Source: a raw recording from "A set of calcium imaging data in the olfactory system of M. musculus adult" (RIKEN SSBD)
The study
In vivo two-photon GCaMP imaging of the adult mouse olfactory system, covering sensory neuron cell bodies, their axon terminals in glomeruli, and mitral/tufted cell dendrites and cell bodies. The collection compares activity during nasal airflow and during odors at several dilutions.

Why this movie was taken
It is one trial (field posterior1, trial 2) of a series with repeated trials at airflow rates including 50, 100, 200 and 300. The signal is from mitral/tufted cell dendrites in olfactory bulb glomeruli; GCaMP (variant not recorded) brightens when calcium rises. The stimulus is nasal airflow at rate 200, probably mL/min. Its times are not recorded; onset at about 13 s is only inferred from signal timing in sampled trials of the series, and the end is unknown. Both panels show the same 509 x 509 µm field (1.99 µm per pixel). Left: fluorescence in gray, fixed contrast. Right: dF/F against the mean of 0-9 s; black no change, red +30%, yellow +80%, white +150% or more, blue -25%, cyan -50%. There are 104 frames, 0.429 s apart, from 0.0 to 44.2 s, as a 3-frame running mean. Motion and bleaching are uncorrected and detector offset is not subtracted. Individual sniffs are not resolved; fast flicker or banding may be aliasing. The trial was not chosen for its content and may be uneventful.

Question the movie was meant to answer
Does fluorescence in the mitral/tufted dendrites change during nasal airflow at this rate and, if so, where, when and in which direction?

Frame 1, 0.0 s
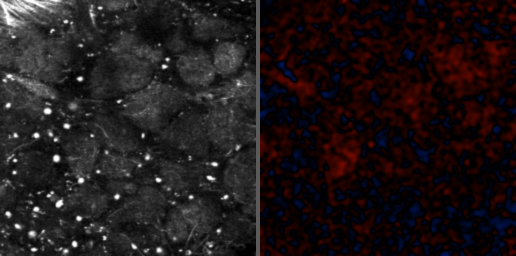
Mitral and tufted cells, the bulb's output neurons, each send an apical dendrite into a glomerulus, where it branches into a tuft and receives glutamate from the axons of sensory neurons that mostly share one odorant receptor. The rounded, faintly textured territories, mostly about 60-130 µm across and packed side by side, are these glomeruli, and the darker seams between them are probably periglomerular cell layers and vessels. Local interneurons inhibit both the sensory terminals and the tufts, so calcium can rise or fall depending on the balance of drive and inhibition. Sensory neurons are known from other work to respond to the pressure of moving air as well as to odor; airflow alone excited sensory axons in roughly half of the glomeruli in rodents (reviewed in PMC13116878). This trial tests which glomeruli respond here, and in which direction.

The tufts are now at rest, well before the inferred onset. GCaMP lies close to its baseline mean nearly everywhere, with only weak, patchy elevations of about 5-8%, the clearest filling a round glomerulus well left of the field's centre, the central glomerulus and a round one at upper right. Because this frame belongs to the baseline window, that slight excess could be spontaneous or breathing-related activity, or early fluorescence not yet bleached. The very bright specks show no matching dF/F signal and are probably autofluorescent or indicator-filled deposits rather than active dendrites.

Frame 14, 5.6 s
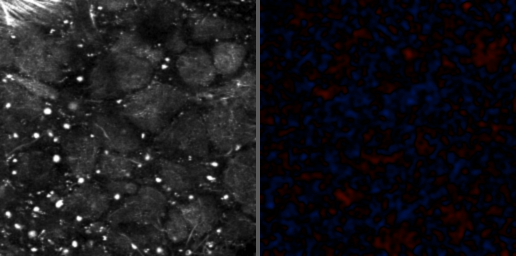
The tufts remain at rest, with small spontaneous fluctuations and no sustained shift before the inferred airflow onset. The early elevation in the round glomerulus well left of centre is gone by 0.9 s, while one in the central glomerulus lasts to about then and fades by 1.7 s. Different timing in separate glomeruli argues against uniform slow bleaching as the whole explanation and fits decaying calcium from spontaneous or breathing-driven input, although a rapid initial loss of fluorescence could contribute.

A small patch in the upper middle dips at 0.9-2.6 s, then recovers and sits slightly above baseline at 4.7 s. Its tufts may have had a brief lull in drive or some local inhibition, but slight tissue movement is also possible: the curved signals along the fibres at upper left look like displacement. By 5.6 s only faint, scattered patches remain. Such small, reversing changes set the background that an airflow response must exceed.

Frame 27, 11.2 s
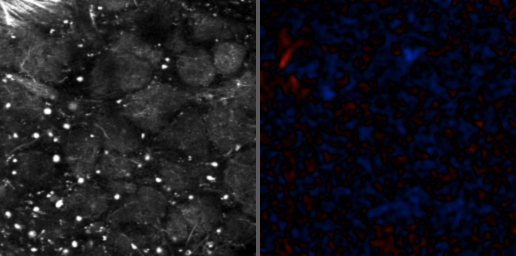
The mitral and tufted cells are still in their resting state, and no glomerulus shows a sustained, whole-tuft rise up to 11.2 s, still before the inferred onset. The main change is local: the upper-left glomerulus rises weakly and diffusely at 8.6 s, then the signal narrows by 10.3-11.2 s to a thin curved process and a short segment below it. The process also becomes clearer in raw fluorescence. One cell's dendrite may be carrying a spontaneous calcium rise while most of the tuft stays quiet, but a slight focal shift bringing that branch into the plane would look much the same, and displacement was already suspected nearby.

The upper-middle patch stays slightly raised from 5.6 to 9.4 s, then falls below baseline by 10.3 s and remains low. This second dip suggests slow fluctuation in drive or inhibition, or recurring tissue movement. Weak elevations in lower glomeruli also come and go, so none looks like an airflow response.

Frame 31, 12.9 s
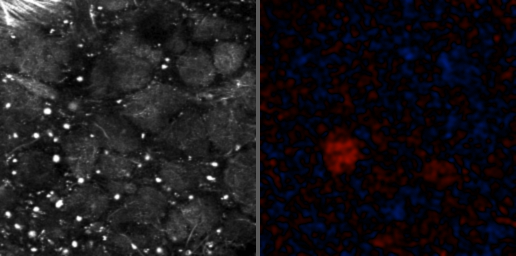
The tufts in two separate glomeruli are now gaining calcium, the first whole-glomerulus rises since the opening frames. The small glomerulus in the lower right half starts faintly at 11.6 s, reaches about 7% above baseline by 12.0-12.4 s and weakens by 12.9 s. The round one well left of centre appears at 12.0 s, holds at about 5%, then strengthens at 12.9 s to roughly 12% on average, 16% in its brightest parts, across about 70 µm. A signal filling a whole territory suggests many tufts sharing input from one receptor type, and the rise stays confined while neighbours remain near baseline, which argues against general movement.

Both are small, and the left one matches a glomerulus that was already raised at the start, so spontaneous or breath-driven bursts are the likelier reading. An early start to the airflow response is not excluded, because onset is only inferred and frame averaging spreads signals about 0.4 s earlier.

The upper-left process fades by 12.4 s, so it was transient, and the upper-middle dip is easing.

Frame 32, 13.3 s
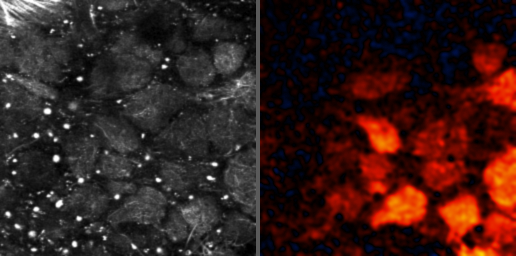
Mitral and tufted tufts in many glomeruli now gain calcium almost together, the first coordinated response in this trial and a good match to the inferred airflow onset. The strongest glomeruli, low in the field, at the right margin and a tapered one just left of centre, rise by about 35-50%, and their raw fluorescence brightens too. Because each frame averages its neighbours, the true step is probably sharper and larger.

The signals fill whole glomeruli and stop at their borders, while the upper-left territories and fibres barely change, which argues against tissue movement. Glomeruli respond unequally, with several at about 15-25% beside the strong ones. The rise is also graded, from nothing across the top of the field to its largest values low down, as expected if a line-by-line scan was part-way through a frame when drive began. Unequal sizes at this moment therefore say little yet about sensitivity to moving air or local inhibition.

The round glomerulus further left that rose at 12.9 s does not join in: it slips from about 12% to 9% while its neighbours surge, so its rise fits a separate spontaneous or breath-driven burst. The small lower-right one rises again with the others.

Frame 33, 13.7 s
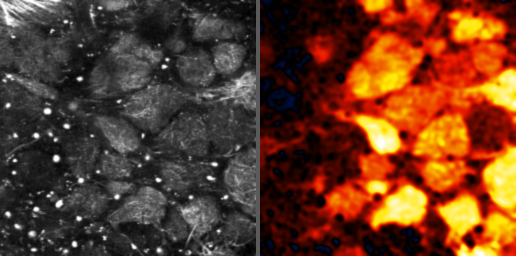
Tufts across the centre and right of the field now take part in a strong, rapidly growing calcium response, so airflow probably drives much more of this bulb region than the first step suggested. The glomeruli that led at 13.3 s more than double, to about 105-130% above baseline. The large upper-middle and upper-right glomeruli climb from near baseline to about 45-75%, and raw fluorescence brightens with them.

The later start in the upper glomeruli could reflect slower or weaker sensory input, but line-by-line scanning across the onset explains it more simply: at 13.3 s only the lower part of the upper-middle glomerulus was lit, and the delay follows position in the field.

Real selectivity remains. One glomerulus near the right margin gains only about 13% between active neighbours, the two round ones at upper right gain about 30% and 45%, and most left-hand territories stay near baseline. Weak receptor drive or local inhibition could explain these.

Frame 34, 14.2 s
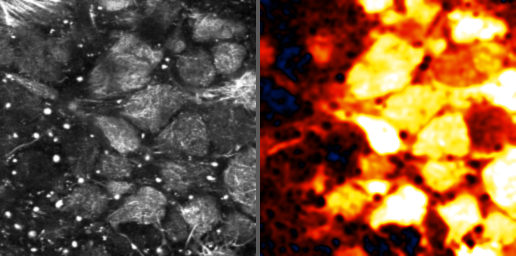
Mitral and tufted tufts are still gaining calcium, and the later glomeruli are catching up with the leaders. The large upper-middle, central and right-of-centre glomeruli climb to about 90-120% above baseline, while the leaders reach or pass 150%, where the scale stops showing differences. Each fills nearly uniformly, as expected if the tufts share one source of input. An abrupt step averaged over three frames would also climb over about this time, so the gradual rise need not mean slow recruitment.

The glomeruli now differ more clearly. The weak right-margin glomerulus stays near 18%, a small one below the bright left-of-centre glomerulus reaches about 55%, and the two round upper-right ones gain moderately, to about 45% and 70%; weak input or local inhibition could hold them back. A thin process at the left margin brightens while its surroundings stay quiet, perhaps a dendrite from an active cell.

Small dips in dim areas on the left and at the bottom could be inhibition, but low baseline fluorescence makes them unreliable.

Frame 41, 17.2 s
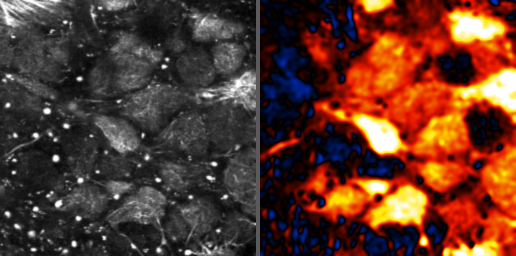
Mitral and tufted tufts pass their peak, and glomeruli separate into transient and sustained responders. Most crest at about 14.6 s, then the large upper-middle and central glomeruli fall from about 130-150% above baseline to 45-55%, mostly by 16.3 s, before levelling off. Peak strength does not predict persistence: two early leaders, at the lower-right and right margin, drop to roughly 30% and 60%, while the left-of-centre and upper-right ones stay near or above 150%, where clipping could hide some decay. If airflow is continuing, sensory adaptation or growing inhibition of terminals and tufts could trim the transient group.

Three weaker responders reverse. The weak right-margin glomerulus and the left one of the round upper-right pair fall to baseline or just below, and the small one below the left-of-centre glomerulus drops to about -5%. Their rises, up to about 50% in the last two, were brief excitation rather than light spilling from neighbours, because they ended while the neighbours stayed bright. Such local dips do not fit general bleaching. Lateral inhibition could cause them, but so could lost sensory drive: during odor responses, falling calcium in these cells nearly always came with falling glutamate input (PMC8059884).

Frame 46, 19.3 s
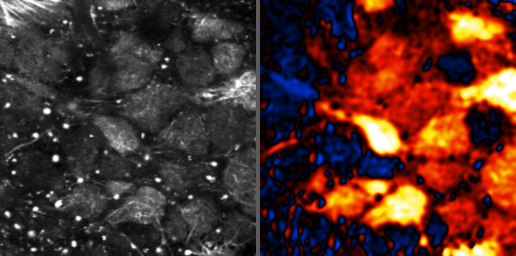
Mitral and tufted tufts have entered a slower phase, in which the transient glomeruli keep losing calcium while the sustained ones largely hold. The large upper-middle and central glomeruli pause at about 45-60% above baseline until 18.0 s, then slip to roughly 25-45%, and a smaller one below the right-of-centre glomerulus falls similarly. The right-of-centre glomerulus ends little changed. The low, bright one dips to about 95% at 18.0 s, then recovers to almost 120%, and the left-of-centre one remains near the top of the scale, with slight loss at its edge. Persistent calcium seconds after the peak suggests that drive, probably airflow, continues in these glomeruli, while adaptation or inhibition trims the others.

Suppression also becomes clearer. The left round glomerulus at upper right sinks from near baseline to uniformly about 5% below it, with a sharp border beside active neighbours, so the loss is local to its tufts, whether through inhibition or reduced sensory input. The dips across the left-hand territories are less certain: the strongest follows a fibre, and the specks show that the tissue has moved sideways by almost 1 µm since onset, so displacement or slight focal change could contribute.

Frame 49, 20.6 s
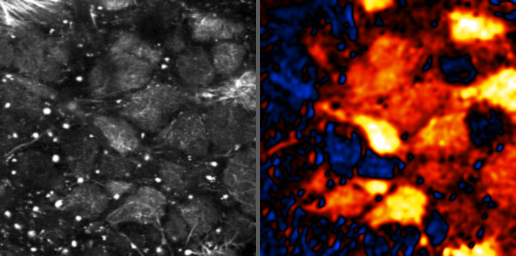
Mitral and tufted tufts now shift in opposite directions, so the slow phase is not one shared decay. The low, bright glomerulus sags from roughly 120% to 90% above baseline, its left neighbour from about 60% to 50%, and the right-of-centre and right-margin ones lose calcium too. The upper-middle and central glomeruli, which had been falling, instead regain by about 10%. Separate adaptation and inhibition in each glomerulus could do this, but gains lie higher in the field and losses lower, so a shared rhythm such as breathing, sampled line by line, could also produce it. Because the left-of-centre and upper-right glomeruli stay strong, there is no sign yet of a general loss of drive.

Suppression deepens slightly left of the bright left-of-centre glomerulus, where a patchy dip becomes a more uniform, bounded territory about 9% below baseline. This is the round glomerulus that burst shortly before onset, so its tufts may be losing ongoing activity through local inhibition or reduced input. The dip along the left-hand fibre barely changes, and displacement remains a possible cause there. The thin left-margin process keeps fading, consistent with calcium falling in a single dendrite, or with the same displacement.

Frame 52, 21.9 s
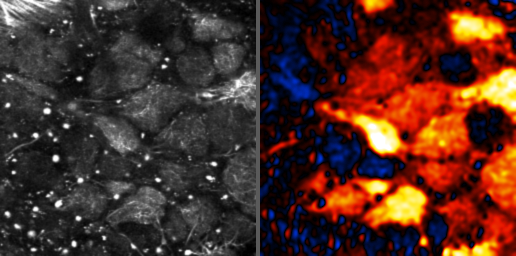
Mitral and tufted tufts swap direction relative to the last interval. Calcium in the large upper-middle glomerulus falls steadily from roughly 45% to 25% above baseline, and the bright upper-right one sags from about 115% to 100%. The right-margin glomerulus regains about 20%, the right-of-centre and lower-right ones a little less, while the central one gains about 10% by 21.5 s and then slips back slightly.

These reversals ride on a maintained response. They follow position more than glomerular identity: since about 17 s the tufts have swung with a period near 3 s, and the swing arrives later lower in the field. Independent drive and inhibition in each glomerulus would not order themselves this way. Breathing-linked or pulsed drive, too fast for the frame rate and sampled line by line, would alias into such a slow wave.

The left-of-centre glomerulus stays near 120%, above 150% in its brightest parts, so strong input probably continues. Its two suppressed neighbours and the left round upper-right glomerulus stay about 5-10% below baseline. Bleaching would not pick out these territories.

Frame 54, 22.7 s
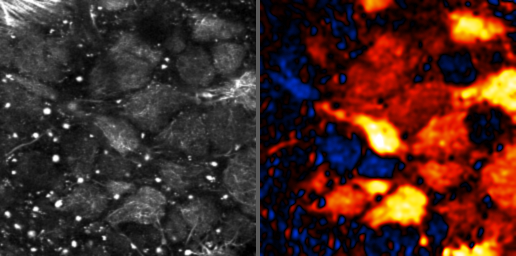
Mitral and tufted tufts in the middle of the field now lose calcium quickly. The central glomerulus drops from roughly 40% to 20% above baseline, while the right-of-centre one falls from about 55% to 40%. The right-margin and lower-right glomeruli give back part of their recent gain. The upper-middle one stops falling and recovers slightly, and the low, bright glomerulus slips only from about 100% to 93%.

Losses that were highest in the field have therefore reached its middle, which makes aliased breathing-linked or pulsed activity more plausible than independent adaptation in each glomerulus. The delay between the top and the bottom exceeds one second, longer than a single frame takes, which a slow rhythm shared by all the tufts could not produce but aliasing could.

The left-of-centre glomerulus falls from about 120% to 105%, though its brightest part stays near 150%, so strong input probably persists. The left round upper-right glomerulus and the territory left of the left-of-centre one stay below baseline, so whatever suppresses them continues.

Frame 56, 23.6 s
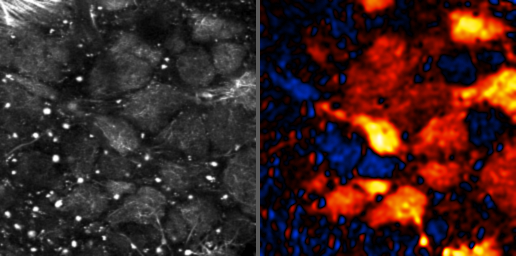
Mitral and tufted tufts low in the field now lose calcium, but they are not alone. The low, bright glomerulus falls from roughly 93% to 55% above baseline, mostly after 23.2 s, the low right-margin one from about 42% to 25%, and the lower-right one nears baseline. The strong glomerulus higher at the right margin drops from about 100% to 65%, and the left-of-centre and upper-right ones lose about 10-20%, while the upper-middle and central ones hold near 20%. The descending wave alone would not lower the strong glomeruli at several levels together, so drive may be starting to fade more generally.

A thin process below the low, bright glomerulus becomes distinct by 23.6 s, joining the tuft to a compact bright spot. The spot itself gains calcium, from about 55% to 75% above baseline, as the tuft declines. The pair probably belongs to one cell, a dendrite leading to a cell body, whose activity increases while the surrounding tufts quieten.

The weak right-margin glomerulus moves from patchy to more uniform suppression, about 4% below baseline, through inhibition or lost input. The left-of-centre one still averages near 90%, so it probably keeps substantial input.

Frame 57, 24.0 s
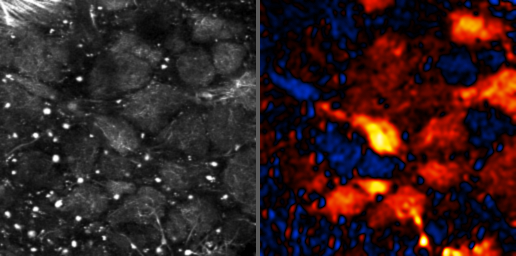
Mitral and tufted tufts now lose calcium across much of the field at once, so drive is probably falling more generally. The low, bright glomerulus drops from roughly 55% to 35% above baseline, the strong one at the right margin from about 66% to 43%, the upper-right one from about 70% to 50%, and the right-of-centre and lower right-margin ones fall by a third to a half. The upper-middle glomerulus declines too, so aliased breathing moving from top to bottom no longer explains the loss well by itself. Airflow may have ended about 10 s after the inferred onset, though a shared dip in breathing-linked drive remains possible.

The left-of-centre glomerulus and the small one above the low, bright glomerulus fall less, by about a tenth, to roughly 80-85%. Their tufts may still receive input, or clear calcium more slowly. The thin process and its bright spot do the opposite of their tuft: the spot climbs from about 77% to 94%. A cell that gains calcium as its neighbours lose it may be released from inhibition, or driven by the ending of the stimulus. Suppressed glomeruli stay below baseline, so the cause of their suppression has not yet lifted.

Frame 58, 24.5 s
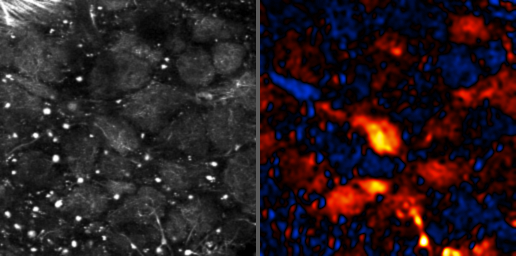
Mitral and tufted tufts keep losing calcium across the field, which strengthens the idea that airflow has ended, or at least that its drive has collapsed, about 11 s after the inferred onset. The upper-right and strong right-margin glomeruli fall by about two thirds, to roughly 15-20% above baseline. The right-of-centre and low, bright ones fall to around 7% and 20%, and the upper-middle and central ones are near baseline or only about 15% above it. The left-of-centre glomerulus declines more steeply too, from about 80% to 60%, so its tufts were slower to lose input or to clear calcium.

The lower-right glomerulus slips slightly below baseline, and the right round upper-right one becomes more uniformly low. Inhibition outlasting excitation could do this, as could sensory input falling below its resting level. Suppression beside the left-of-centre glomerulus halves as that neighbour weakens. Lateral inhibition predicts this, but so does any effect of airflow itself, since both would end together.

The small glomerulus above the low, bright one and its left neighbour fall only slowly, so recovery remains uneven. The spot at the end of the thin process reaches about 105%, its highest level yet, while its tuft is nearly silent, further evidence of a separate cell active at the end of the response.

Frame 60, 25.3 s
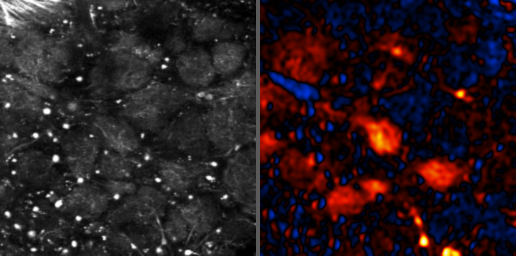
Most mitral and tufted tufts complete their fall toward rest, which further supports a loss of airflow drive, but a few now gain calcium. The upper-right, strong right-margin and low, bright glomeruli reach near baseline, and the central one dips about 5% below it. The left-of-centre glomerulus sinks to roughly 40% above baseline, and the small one above the low, bright glomerulus also declines, so both are late to recover rather than still strongly driven.

The small glomerulus below the right-of-centre one climbs from about 22% to 33%, and the upper-left territory rises weakly and diffusely. Release from inhibition as neighbours fall silent could cause this, as could a breath-driven burst. The suppressed tufts beside and below the left-of-centre glomerulus return almost to baseline as it fades; lateral inhibition would predict that, but so would sensory input recovering once airflow ends.

Single structures also mark the end of the response. A spot about 13 µm across at the inner tip of the emptied right-margin territory more than doubles, from about 30% to 70%, and is probably a cell body or thick dendrite becoming active. The thin process below the low, bright glomerulus begins to fade, from 62% to 42%, as expected of a calcium transient past its peak.

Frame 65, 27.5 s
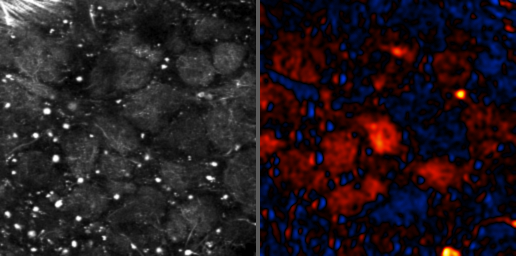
Mitral and tufted tufts now overshoot in opposite directions as the airflow response dies away. The low, bright glomerulus, one of the strongest responders, sinks evenly to about 5-7% below baseline from 26.2 s, while the territory left of the left-of-centre glomerulus, suppressed during the response, climbs to roughly 15% above baseline by 27.0 s. The left round upper-right glomerulus, also suppressed before, rises about 5% above baseline. Uniform bleaching would not raise any of them. The mirror pattern fits tufts released from inhibition beside driven tufts left inhibited, and equally fits sensory inputs rebounding in opposite directions once airflow stops.

The left-of-centre glomerulus decays slowly to about 27%, and its lower neighbours also fade. The small one below the right-of-centre glomerulus peaks at 25.7 s and then falls, so its gain was brief.

Single cells complete transients of their own. The spot at the inner tip of the right-margin territory peaks near 95% at 26.6 s and begins to fade. The thin process and its spot below the low, bright glomerulus decay smoothly to near baseline by about 27 s, as falling calcium would. A fibre at the lower right margin appears at 27.0 s, either a brief dendritic signal or slight displacement.

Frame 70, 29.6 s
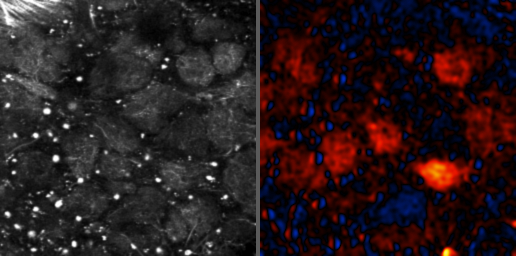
Mitral and tufted tufts are not simply settling to rest, because a few glomeruli regain calcium several seconds after the main response collapsed. The small glomerulus below the right-of-centre one climbs from about 20% to 50% above baseline by 29.2 s, then holds, exceeding its brief peak at 25.7 s. The left round upper-right glomerulus, suppressed earlier, starts later and reaches roughly 15% by 29.2 s. Rebound from inhibition fits the second better than the first; breath-driven or spontaneous sensory input could drive both.

Undershoot recovers unevenly: the central and right-of-centre glomeruli return close to baseline, while the low, bright one stays about 7% below it. The left-of-centre glomerulus keeps fading, to just under 20%. Its left neighbour dips around 28.3 s and rises again, so its elevation looks more like fluctuation than a single rebound.

The spot at the inner tip of the right-margin territory decays from about 80% to 15%, the smooth fall of a calcium transient in one cell. The lower-right fibre and the upper-left fibre's dip both fade by about 29 s. The specks keep the sideways offset they gained during the response, so tissue settling back is not the obvious cause.

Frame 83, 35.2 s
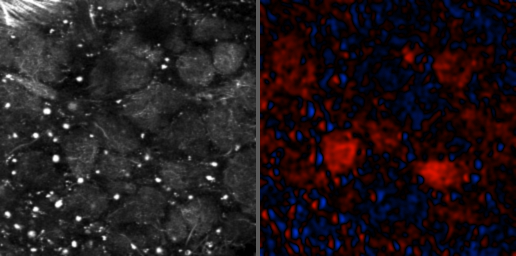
Mitral and tufted tufts settle further toward rest, with activity persisting in two glomeruli. The small glomerulus below the right-of-centre one falls from about 48% to 26% above baseline by 30.5 s, holds near 30% until 32.6 s, sinks to 15% at 33.9 s and ends near 20%. Such uneven decay suggests fluctuating input, perhaps breath-driven, rather than passive calcium clearance alone. The left-of-centre glomerulus almost reaches baseline by 33.5 s, then stays only weakly raised.

Its left neighbour, suppressed during the response, instead holds at about 15%, filling its territory evenly up to a sharp border, with at most a slight gain to 18% by 35.2 s. Continuing release from inhibition could contribute, but an elevation lasting this long after the airflow response collapsed could equally be spontaneous or breath-driven drive. The left round upper-right glomerulus eases from about 16% to 7%.

The upper-middle glomerulus slips to baseline or just below it from about 32.6 s, and the central one stays about 3% below, which could be weak inhibition or a small change of focus. The low, bright glomerulus's undershoot becomes patchier and shallower by 35.2 s, about 3%, as expected if inhibition is wearing off; bleaching would not reverse.

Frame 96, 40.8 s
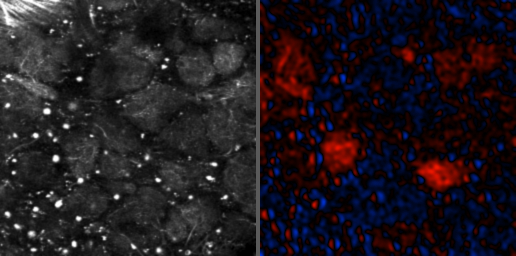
Mitral and tufted tufts now show mainly ongoing, local activity rather than decay of the airflow response. The small glomerulus below the right-of-centre one climbs to about 35% above baseline at 36.0-36.5 s, falls to roughly 5-10% by 37.8-39.1 s, then recovers to just over 20% by 39.9 s. The suppressed-then-raised left neighbour of the left-of-centre glomerulus sags to about 15%, briefly reaches 25% at 39.9 s, and eases again. They part at 36.0 s but rise together at 39.9 s, so each probably has its own sensory input, with some shared breath-driven drive possible. Repeated reversals make a single rebound from inhibition unlikely.

The low, bright glomerulus dips again to 6-7% below baseline at 36.9-39.9 s, so my claim that its undershoot was wearing off was premature.

The spot below the left round upper-right glomerulus, about 13 µm across, lights up again. It rises to about 45% by 36.9 s and decays to baseline by 39.9 s, repeating at half the size the transient it made after the collapse. Two fast rises with slower decays in one place are what a spiking cell would give, so it is probably a juxtaglomerular cell body or a thick dendrite. Tissue shift better suits the streaky upper-left rise.

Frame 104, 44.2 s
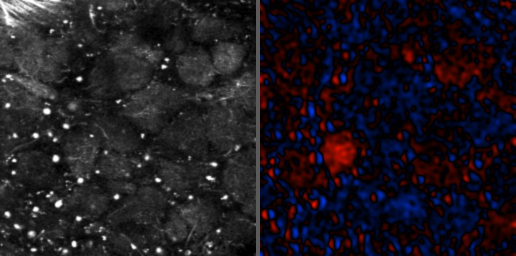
Mitral and tufted tufts end the trial near rest, with local activity still continuing. The small glomerulus below the right-of-centre one holds at roughly 20-25% above baseline until 42.1 s, then falls to about 3% by 44.2 s. The left neighbour of the left-of-centre glomerulus sags to about 10% by 42.9 s but recovers to 17%. Their opposite ends support largely separate inputs, although the shared fall near 42.9 s could be breath-driven.

The low, bright glomerulus finishes about 8% below baseline, about 20 s after its response collapsed. That is long for ordinary synaptic inhibition. Bleaching is not the obvious answer either, because the right-of-centre glomerulus is back at baseline and quiet tissue is no dimmer than at the start. A small change of position or focus is possible: the specks show paired gain and loss on opposite sides, from a sideways shift of almost 1 µm that arose during the response and never reversed. The upper-left streaks fade.

Overall, tufts in many glomeruli gained calcium from about 13 s, some were suppressed, and most drive ended near 24 s. Linking this to airflow still rests on inferred timing.

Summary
Mitral and tufted cells spread apical tufts inside glomeruli, where sensory axons excite them and local interneurons restrain both partners. For about 12 s the tufts stayed near rest, with small local fluctuations. From 13.3 s many glomeruli gained calcium almost together, peaking near 14.6 s at about 100-150% above baseline or more, while most left-hand territories stayed quiet. The slight head start of the lower glomeruli fits line-by-line scanning across a sudden onset.

Glomeruli then diverged. The large upper-middle and central ones fell to 45-55% by about 16-17 s, whereas the left-of-centre and upper-right ones stayed strong. Several others sank 2-12% below baseline, through lateral inhibition or lost sensory drive. A wave of about 3 s, arriving later lower in the field, rode on the response and is probably aliased breathing-linked or pulsed drive. Calcium collapsed across the field between about 23.5 and 25.3 s, latest in the left-of-centre glomerulus. Afterwards some formerly suppressed tufts rose above baseline, and one strong responder stayed below it until the end. Two small cell-like structures gained calcium as the tufts fell silent. Local activity continued to 44.2 s. A sideways shift of almost 1 µm during the response left paired gains and losses around bright specks.

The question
Largely answered. Dendritic fluorescence clearly changes during the presumed airflow. Many glomeruli across the centre, right and lower field brighten from 13.3 s, strongly by 13.7-14.2 s, and most lose the signal by 25.3 s. About 64% of the field exceeds 20% at 14.6 s. Raw fluorescence brightens too, and signals stop at glomerular borders, so movement alone cannot explain them. Fewer glomeruli darken: the left round upper-right one, a right-margin one (weakly), and those left of and below the left-of-centre one. Bleaching does not explain these, because quiet tissue does not dim steadily and the left neighbour later rises above baseline. Three other trials at this rate show nearly the same onset, divergence, suppression and collapse, and one trial at rate 50 shows the same onset but a much shorter response in most glomeruli. This supports airflow as the cause. Stimulus times are not recorded and no no-flow trial was checked, so the end of flow near 24 s remains inferred.

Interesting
1. Airflow may silence tufts that are active at rest. The territory left of the left-of-centre glomerulus bursts before onset (12% at 12.9 s), is suppressed at 21.9 s and is about 15% above baseline afterwards; the suppression and later rise recur in the three repeats. Lateral inhibition is one candidate, but reduced sensory drive is as good: in odor responses suppressed calcium nearly always came with suppressed glutamate input (PMC8059884), and strong lateral inhibition was scarce (PMC6367436). High confidence in the suppression, low in its cause. Test by imaging sensory terminals and blocking inhibition locally.

2. Responders are transient or sustained regardless of peak strength, and the difference repeats across trials. At rate 50 the low, bright glomerulus loses its plateau, so persistence depends on flow. Receptor adaptation or presynaptic inhibition could differ between glomeruli. Test with longer, timed airflow while imaging terminals and tufts together.

3. The small glomerulus below the right-of-centre one never settles after the collapse, reaching about 50% at 29.2 s and fluctuating until 42 s. Similar late activity follows the other rate-200 trials, with different fluctuations, but not the rate-50 trial, so it is probably an after-effect of strong flow. Low confidence in the mechanism. Test by recording respiration, imaging faster and occluding the nostril after airflow.

4. Single structures may signal the end of airflow. A thin process and spot below the low, bright glomerulus brighten from 23.6 s and peak near 24.5 s, and a 13 µm spot inside the right margin peaks at 26.6 s. Both recur in the three repeats, which displacement would hardly do. Release from inhibition could drive them. Test by filling or recording the cells while varying flow duration.

